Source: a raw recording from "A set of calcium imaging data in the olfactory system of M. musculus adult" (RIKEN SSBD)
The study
In vivo two-photon GCaMP imaging at several stages of the adult mouse olfactory system, comparing activity during nasal airflow (natural breathing, artificial sniffing or continuous flow) and during odors at several dilutions.

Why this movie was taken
It is one recording of a series pairing guaiacol or acetophenone with periodic or continuous airflow. Here: guaiacol 1:1000, periodic airflow, one artificial sniff per 0.6 s (inferred from labels and signals). The olfactory bulb is filmed; the signal is inferred to come from mitral/tufted cell dendrites in glomeruli. GCaMP variant not recorded. Both panels show the same 509 x 24 µm strip, 0.66 µm per displayed pixel. Top: fluorescence (gray), lightly smoothed. Bottom: dF/F against the mean of 47-52 s, blurred by 4 µm: black no change, red +30%, yellow +80%, white +150% or more, blue -25%, cyan -50%. The 207 frames, 0.106 s apart (each the mean of 3 scans), cover 47.0-68.8 s of a 76 s recording. Odor onset is not recorded; about 54 s is inferred from sampled trials of this series. No motion or bleaching correction, so movement or focus shifts can mimic signal; individual cells are not labelled.

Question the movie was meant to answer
Does fluorescence along the strip change with the sniff cycle and around the inferred odor time, and if so where, when and in which direction?

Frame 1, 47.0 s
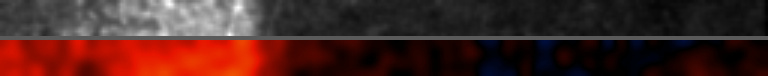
Olfactory sensory neurons that express the same receptor send their axons from the nose into shared glomeruli of the olfactory bulb. There they release glutamate onto mitral and tufted cell dendrites, while periglomerular and short-axon interneurons regulate the input. Calcium entering active dendrites raises GCaMP fluorescence, so the signal here probably reports the excitation of whole glomerular tufts. From other work, sensory neurons in about half of all glomeruli also respond to airflow itself (reviewed in PMC13116878), so sniffing alone can drive glomeruli rhythmically. The experiment asks how guaiacol changes activity that is already paced by a sniff every 0.6 s.

The odor is probably still about 7 s away, yet one stretch of neuropil, at least 175 µm long and cut off by the end of the strip, is already active. It is much brighter at rest than its neighbors and stands about 20-40% above its own 47-52 s mean, with a steep edge where both brightness and excess fall off together. That width would suit one large glomerulus or two adjacent ones. The dimmer tissue beyond stays within about 10% of its mean, which argues against a field-wide change. The active tufts are probably near the peak of an airflow-driven calcium transient, but spontaneous bursting, or a focus shift affecting this region, cannot be excluded until the following sniffs show whether the rise repeats.

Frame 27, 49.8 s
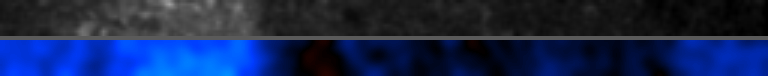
The bright glomerular tuft is cycling between excitation and recovery, as expected if each artificial sniff drives it through airflow-sensitive sensory neurons before any odor. It swings from about 30% above its mean to about 35% below and back, peaking every 0.6 s, most recently near 49.4 s, and is now low again. Each rise takes about 0.2 s and each decay about 0.4 s, as in a calcium transient. In a companion recording of the same strip with continuous airflow this rhythm is absent before odor, so the pulses of air, not spontaneous bursting, pace it.

The present deficit is therefore probably the trough between sniffs, not inhibition below rest, because the reference mean averages over the cycle.

The dimmer neuropil swings less but also follows the sniff: about ±15% at its far end and ±5-10% between, where the peaks come about 0.1 s after the tuft's. Weak, slightly later sensory input could explain this, although scattered light may add to it. The tuft's structure shifts sideways by well under 1 µm; a focus shift locked to airflow could still contribute.

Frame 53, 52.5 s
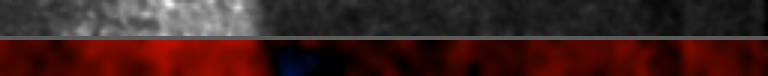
The bright glomerular tuft keeps following the sniffs, with no visible change that would signal odor. Its main part still peaks about 30% above its mean on every cycle, falls to about 30-35% below at 51.6 s and is about 15% above and declining now. A steep climb just after each trough and a slower decline fit a brief burst of airflow-driven input followed by calcium clearance and indicator decay.

The far-end neuropil rises and falls with the tuft at about half the amplitude, strengthening the case for weak sniff drive there. The stretch before it is still dark at 51.1 s while the tuft is already high, then peaks near 51.3 s as the tuft declines. It does so on each cycle, about 0.1 s after the tuft, so its drive is weak but late, not irregular.

Bright spots within the tuft hold their places, so sideways motion is small. A small patch just beyond its edge barely changes, by only 2-3% and weakly in step with the tuft, so nothing here reports local inhibition.

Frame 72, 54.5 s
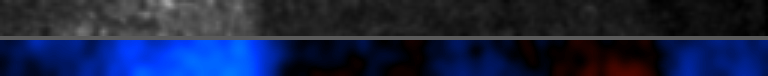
The bright glomerular tuft is still driven by each sniff, and nothing yet marks guaiacol's arrival. It falls to about 33% below its mean at 52.8 s, peaks about 30% above at 53.6 and 54.2 s, and is now about 25-30% below. On the 0.6 s cycle, these two peaks match the phase and height seen at 47.0 s, so they are not an odor-enhanced response. Fluorescence roughly halves within 0.3 s of the peak, probably through rapid calcium clearance and indicator decay, though airflow-locked focus movement could add to it.

The far-end neuropil again mostly follows the tuft. The dim stretch between them peaks later: much of it is highest at 53.1 s, as the tuft declines, but near its mean at 53.6 and 54.2 s, when the tuft is high. This repeats the lag of about 0.1 s, perhaps because glomeruli there receive later or slower sensory input. A single focus shift shared by the whole strip would not produce such a lag.

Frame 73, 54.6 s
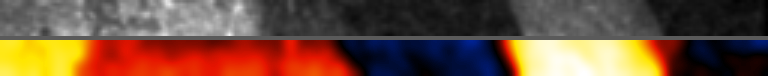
Guaiacol has probably reached the nose on this sniff. Within 0.1 s, a roughly 100 µm stretch of previously dim neuropil jumps from little above its mean to +100-150% or more, with sharp, slanted borders that suggest a single glomerulus. Its dendrites were at most weakly driven by airflow before, so guaiacol-sensitive sensory neurons probably now excite them together. A repeat trial shows the same jump in the same stretch at the same time, which fits a timed stimulus. The bright tuft's edge holds its place, arguing against sideways motion, though a focus shift still needs excluding.

Recruitment is selective. The outer 55 µm of the bright area reaches about +80%, while the rest reaches 25-30%, near its usual peak; this step supports two adjacent glomeruli. A 55 µm zone beyond the tuft's edge also rises, while the next stretch stays slightly below its mean and the far end near it.

The tuft was in its trough at this phase of earlier sniffs, as at 52.8 s, so its rise is about 0.1 s early, perhaps because odor speeds receptor drive. The next sniffs must confirm this.

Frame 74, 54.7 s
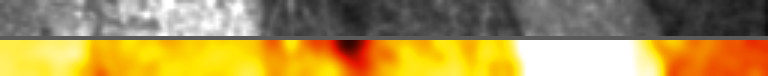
Excitation has spread to nearly all of the glomerular neuropil within 0.1 s, so the previous step's selectivity was one of timing and strength, not of which glomeruli respond. The first-recruited glomerulus now exceeds +150% over most of its width. The stretch beside it goes from slightly below its mean to about +75%, and the far end from near its mean to about +45-50%. These later rises probably reflect sensory neurons with lower guaiacol affinity that reach threshold later in the sniff. Lateral excitation or scattered light from strong responders could add to them.

The bright tuft's main part climbs to about +75-80%, more than twice its airflow-only peaks, and its outer part to about +105%. This strengthens the case for an odor response.

A narrow dark gap stays partly near its mean where early and late zones met, probably a glomerular boundary or vessel. With steady tuft edges, it argues against uniform brightening or sideways motion, though not fully against a focus shift.

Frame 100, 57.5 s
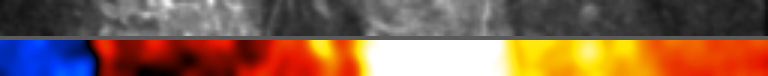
Guaiacol now separates the glomeruli by how they sustain their response. The outer zone of the bright area reverses, falling from about +105% to its mean by 56.1 s and to about -20% now, even at sniff phases where it used to peak. Its main neighbor keeps pulsing with the sniff, between lows of +5-25% and highs of +75-80%. Their sharp border supports two separate glomeruli and argues against field-wide focus loss or bleaching. Receptor adaptation or inhibition, either of sensory terminals or by local interneurons, could silence the outer tuft. The present value alone does not show suppression below rest.

The first-recruited glomerulus remains coupled to the sniff, swinging from above +150% to about +65-80%. The zone beside the bright tuft pulses too, between about +30-60% and +110-120%. The slower stretch started 0.1 s late but exceeds +150% in places within about 0.3 s of onset, dips to about +100% near 55.3 s, and then stays above +150%. Its swings shrink as its lows fill in, which suggests input that outlasts each sniff or calcium cleared slowly between them. Its late start could still reflect lower receptor affinity.

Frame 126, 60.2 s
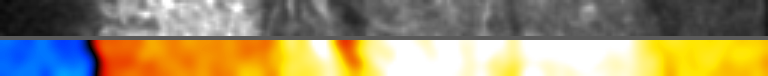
Guaiacol now holds the glomeruli in distinct timing patterns. Near 58.9 s, early in the sniff, the first-recruited glomerulus already exceeds +150% and the bright tuft's main part is at about +45%, while the far end is only about +20%. Folded on the 0.6 s cycle, the far end then climbs to about +80% and decays more slowly than the tuft, which falls to near its mean at 59.3 s. The far end thus again responds late, as it did at odor onset. Differences in receptor activation or local circuits could set this order, which a single shared focus shift would not explain.

The slow stretch stays mostly near or above +150% but is still weakly paced by the sniff. Its fluorescence is lowest near 58.9 s, when its neighbor is rising, and highest near 59.2 s, about 0.2 s after that neighbor's peak.

The outer tuft has lost its sniff swing and sinks slowly from about 20% to 30% below its mean. That is now slightly under its own airflow-only troughs of about -25%, so adaptation or inhibition has probably removed its sniff drive; suppression below an undriven rest remains unproven.

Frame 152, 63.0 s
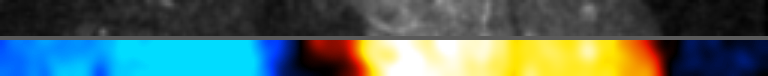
Guaiacol's drive has probably ended or failed in part of the field, while two glomeruli stay excited. Between 60.2 and 60.7 s the far end falls from about +80% to below +10% and then stays within about 10% of its mean. The zone beside the bright tuft also drops from about +100% to +25%, then drifts to its mean. In the companion recording with continuous airflow, odor pulses stop driving the glomeruli at about the same time, which supports odor offset.

The tuft's main part falls from about +55% to -35%, recovers to about -20% by 61.2 s, then sinks to -50% or lower. It stays low at 62.0 and 62.6 s, sniff phases where airflow alone gave peaks, so its sniff drive is largely lost. This is deeper than its airflow-only troughs, suggesting post-odor inhibition or receptor adaptation, although relaxation to an undriven baseline could also contribute.

The first-recruited glomerulus keeps pulsing with every sniff, its highs slipping from about +140% to +110-120% and its lows from about +75-80% to +50%. The slow stretch, still above +100%, now swings more clearly, by 30-40 points, but at a changed phase: it peaks near 61.2, 61.7, 62.4 and 63.0 s, about 0.1 s before its neighbor. Lingering odor or prolonged receptor activity probably sustains both. The companion recording lacks such swings after odor, so the air pulses pace them.

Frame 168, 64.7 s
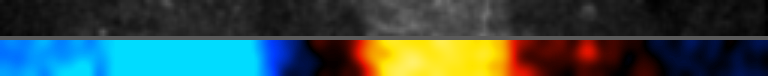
The first-recruited glomerulus is losing its guaiacol drive, but in sniff-sized steps. Its highs fall from about +110% at 63.1 s to +90% at 63.7 and +70% at 64.3 s, its lows from about +40% at 63.5 s to +20% at 64.1 s and +10% now. This probably reflects odor clearing from the nose, each sniff exciting receptors less. A round bright spot, perhaps a juxtaglomerular cell body, follows the same cycle at a higher level.

The slow stretch also cycles, with highs falling from about +135% to +115% and lows from about +90% to +70%. It starts each rise about 0.1 s before its neighbor and is lowest just after the phase at which airflow used to excite the bright tuft. Brief suppression by each sniff, or a response delayed by most of a cycle, would both fit; prolonged input or slow calcium clearance could maintain its high level.

The bright tuft's main part stays at -50% or lower with almost no sniff swing. Because its neighbor still pulses, airflow has evidently not stopped, so adaptation or inhibition probably silences the tuft. The outer tuft stays about 35-40% below its mean apart from a slight lift to about -30% at 64.4 s. The far end and the zone beside the tuft remain near their means.

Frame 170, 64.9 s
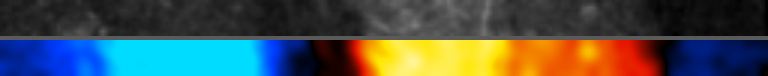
The first-recruited glomerulus takes another sniff-driven input: its dendrites climb from about +10% to roughly +30% and then +45% within 0.2 s, the bright spot reaching about +65-70%. The rise comes about 0.6 s after the previous one and spans nearly the whole glomerulus up to its far-end border. This fits shared sensory input still locked to airflow, probably carrying residual odor, since this glomerulus was at most weakly driven by airflow beforehand.

The outer tuft now rises as well, but one step later: unchanged at 64.8 s, it goes from about -40% to -20%, and a patch of its neuropil brightens. This is larger than its slight lift one sniff earlier, so its airflow drive is probably returning as adaptation or inhibition wanes, though further sniffs must confirm it. The adjoining main part stays at -50% or lower, supporting their separation into two glomeruli.

The slow stretch between the rising regions stays near +85-95% with stable fine structure, arguing against a field-wide focus shift. The far end remains slightly below its mean.

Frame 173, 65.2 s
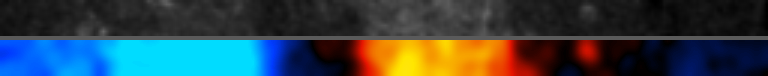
The first-recruited glomerulus now empties almost completely between sniffs, so little sustained guaiacol drive probably remains. Its dendrites fall from about +45% to near their mean within 0.3 s, a trough below the previous +10%; the bright spot keeps about +20-30%. Calcium clearance and indicator decay can evidently be this fast here, so the neighboring slow stretch's persistence is unlikely to reflect the indicator alone.

That stretch falls as well, from about +95% to +60% at 65.1 s, then levels off while the first glomerulus keeps falling. Because its preceding sniffs brought falls of about 35-45 points at the same phase, most of this step is its own sniff cycle, on top of a slower decline as its prolonged input weakens.

The outer tuft's rise proves transient: it reaches about -15% at 65.0 s, then sinks to roughly -30%. Its rise and fall on the sniff timescale, after a fainter one on the preceding sniff, support returning airflow drive. The main tuft stays near or below -50%, and the far end barely changes, arguing against field-wide defocus.

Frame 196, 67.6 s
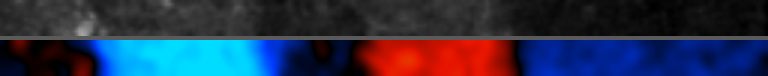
The outer tuft is regaining its airflow drive with every sniff, now that guaiacol's direct effects are fading. Its peaks climb from about +10% at 65.5 s to +30% at 66.2 s, +55% at 66.8 s and +65% at 67.4 s, all at its pre-odor peak phase, while its troughs rise from about -35% to -15%. This steady growth supports recovery from adaptation or inhibition. The last three peaks exceed its pre-odor highs of about +20-25%, perhaps a rebound or residual odor. The main tuft, silenced later, lags: its own peaks grow in step but only from about -45% to -30%, and it returns near -50% between them.

The first-recruited glomerulus has probably lost its guaiacol drive. It peaks at about +20% on the 65.5 s sniff, then settles about 10-15% below its mean with only faint swings.

The slow stretch declines with each sniff, its highs from about +95% to +55% and its lows from about +65% to +30%. It is high at 66.0 and 67.2 s and falls whenever the outer tuft peaks. Its cycle is thus nearly opposite to the tuft's, through a long delay or brief suppression by each sniff. This argues against one shared focus shift.

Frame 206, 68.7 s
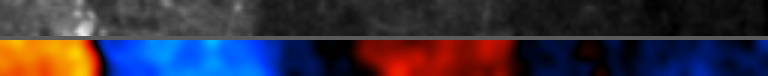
The outer tuft is again driven by every sniff, now harder than before guaiacol. It dips to about -15% at 67.8 s, climbs to about +80% by 68.0 s, falls to about -10% by 68.4 s, then jumps to about +90% at 68.6 s and is already declining. Both rises keep the pre-odor phase, but the highs are three to four times its pre-odor +20-25% and the troughs are shallower. This overshoot, growing over several sniffs and present in a repeat trial, points to rebound after adaptation or inhibition, or to low residual odor; fluorescence cannot separate these.

The main tuft regains the same rhythm from a depressed level, swinging from about -50% to -20% at 68.0 and 68.6 s. Its sniff input is therefore returning, though still reduced.

The slow stretch alternates between about +40-50% and +20%. It is high at 67.9 s and again at 68.4-68.5 s, starting while the outer tuft is low, and it falls as that tuft peaks. This repeats its separate sniff timing and argues against one shared focus shift. The first-recruited glomerulus and far end show only faint swings near or below their means, so little guaiacol drive probably remains there.

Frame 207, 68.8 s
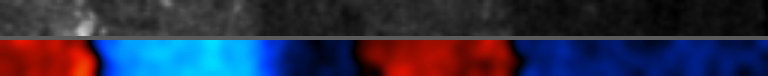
The two adjacent bright glomeruli are clearing calcium after the latest airflow-driven input, on schedule for the sniff cycle. Within 0.1 s the outer tuft falls from about +55-60% to +15-25%, staying higher beside its border, while the main tuft slips from about -30-35% to -40-45%. Relative to their current fluorescence, both lose more than the other regions, as expected if sniff drive has returned mainly here. The main tuft's input probably remains reduced by adaptation or inhibition.

The slow stretch eases to a more even +15-25%, probably a residue of its guaiacol response. The first-recruited glomerulus and far end settle about 10-15% below their means, showing no residual excitation. Because every region dims slightly in this step, a small focus shift may contribute, but cannot explain the unequal losses or earlier opposite phases. The movie ends before the main tuft and slow stretch regain their pre-odor levels.

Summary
In the olfactory bulb, sensory neurons excite mitral/tufted dendrites within glomeruli while local interneurons regulate that input, and GCaMP reports the resulting calcium. From 47.0 to 54.5 s, the bright tuft, later resolved as two adjacent glomeruli, cycled with the 0.6 s sniff, its main part by about ±30% and its outer part by ±20-25%. The far end followed at about ±15%, and the dim stretch between them weakly and about 0.1 s later.

At 54.6 s a previously dim glomerulus jumped above +100%, probably because guaiacol arrived, and within 0.1 s nearly the whole strip was excited. Responses then diverged. The outer tuft lost its rhythm and fell below its mean by 57.5 s, the main tuft kept pulsing, the first-recruited glomerulus pulsed strongly, and a slow stretch, saturated within about 0.3 s, stayed high with shrinking swings.

Around 60.2-60.7 s the far end returned to its mean and the main tuft began sinking to -50% or lower, probably as odor drive ended. The first-recruited glomerulus lost its response in sniff-sized steps by about 65-66 s, while the slow stretch declined further and cycled nearly opposite to the airflow-driven tuft. From about 65 s the outer tuft regained its rhythm with growing peaks, while the main tuft recovered only partly by 68.8 s.

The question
Yes: fluorescence changes with the sniff and around the inferred odor time, differently in each region. Before odor, rhythmic rises and falls are strongest in the bright tuft (47.0, 49.8, 54.5 s). At 54.6-54.7 s nearly all regions rise. By 60.2 s the outer tuft is about 30% below its mean while the others are raised; by 65.2 s the main tuft is also low and the slow stretch still high.

The movie answers clearly where, when and in which direction fluorescence changes. Companion recordings of the same strip help with cause: continuous airflow abolishes the pre-odor rhythm, a repeat guaiacol trial reproduces the sequence, and acetophenone gives a different pattern. Whether guaiacol is the cause remains partly inferred, because odor timing is not recorded and there is no odor-free trial. Small airflow-locked focus shifts remain possible but cannot explain the separate phases.

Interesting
1. The two adjacent tuft glomeruli share airflow drive but lose it at different times: the outer one within about 2-3 s of the inferred onset, the main one only about 6 s after onset, as odor ends. With acetophenone the roles differ: the outer one keeps pulsing while the main one is suppressed during odor. This could reflect receptor adaptation or inhibition; elsewhere, suppressed mitral/tufted calcium was nearly always matched by reduced glutamate input (PMC8059884). I am confident in the timing, not the mechanism. Imaging sensory terminals alongside the dendrites, and locally blocking GABA receptors, would help separate them.

2. The slow stretch outlasts its neighbors and changes its sniff phase: it peaks about 0.1 s after the tuft before and during odor, but nearly opposite to airflow drive afterwards. This could reflect prolonged receptor input with brief suppression at each sniff, or a long delay in local circuits. I am confident in the phase change, which recurs in the repeat trial, but not in its cause. Glutamate imaging and varied sniff intervals would test it.

3. The outer tuft returns with peaks growing from about +10% to +90%, well above its earlier +20-25%. This could be rebound or residual odor. My confidence that the overshoot is real is good, because it grows over six sniffs and recurs in the repeat trial. Longer recordings with odor-free trials, a photoionization detector and motion correction would distinguish these.

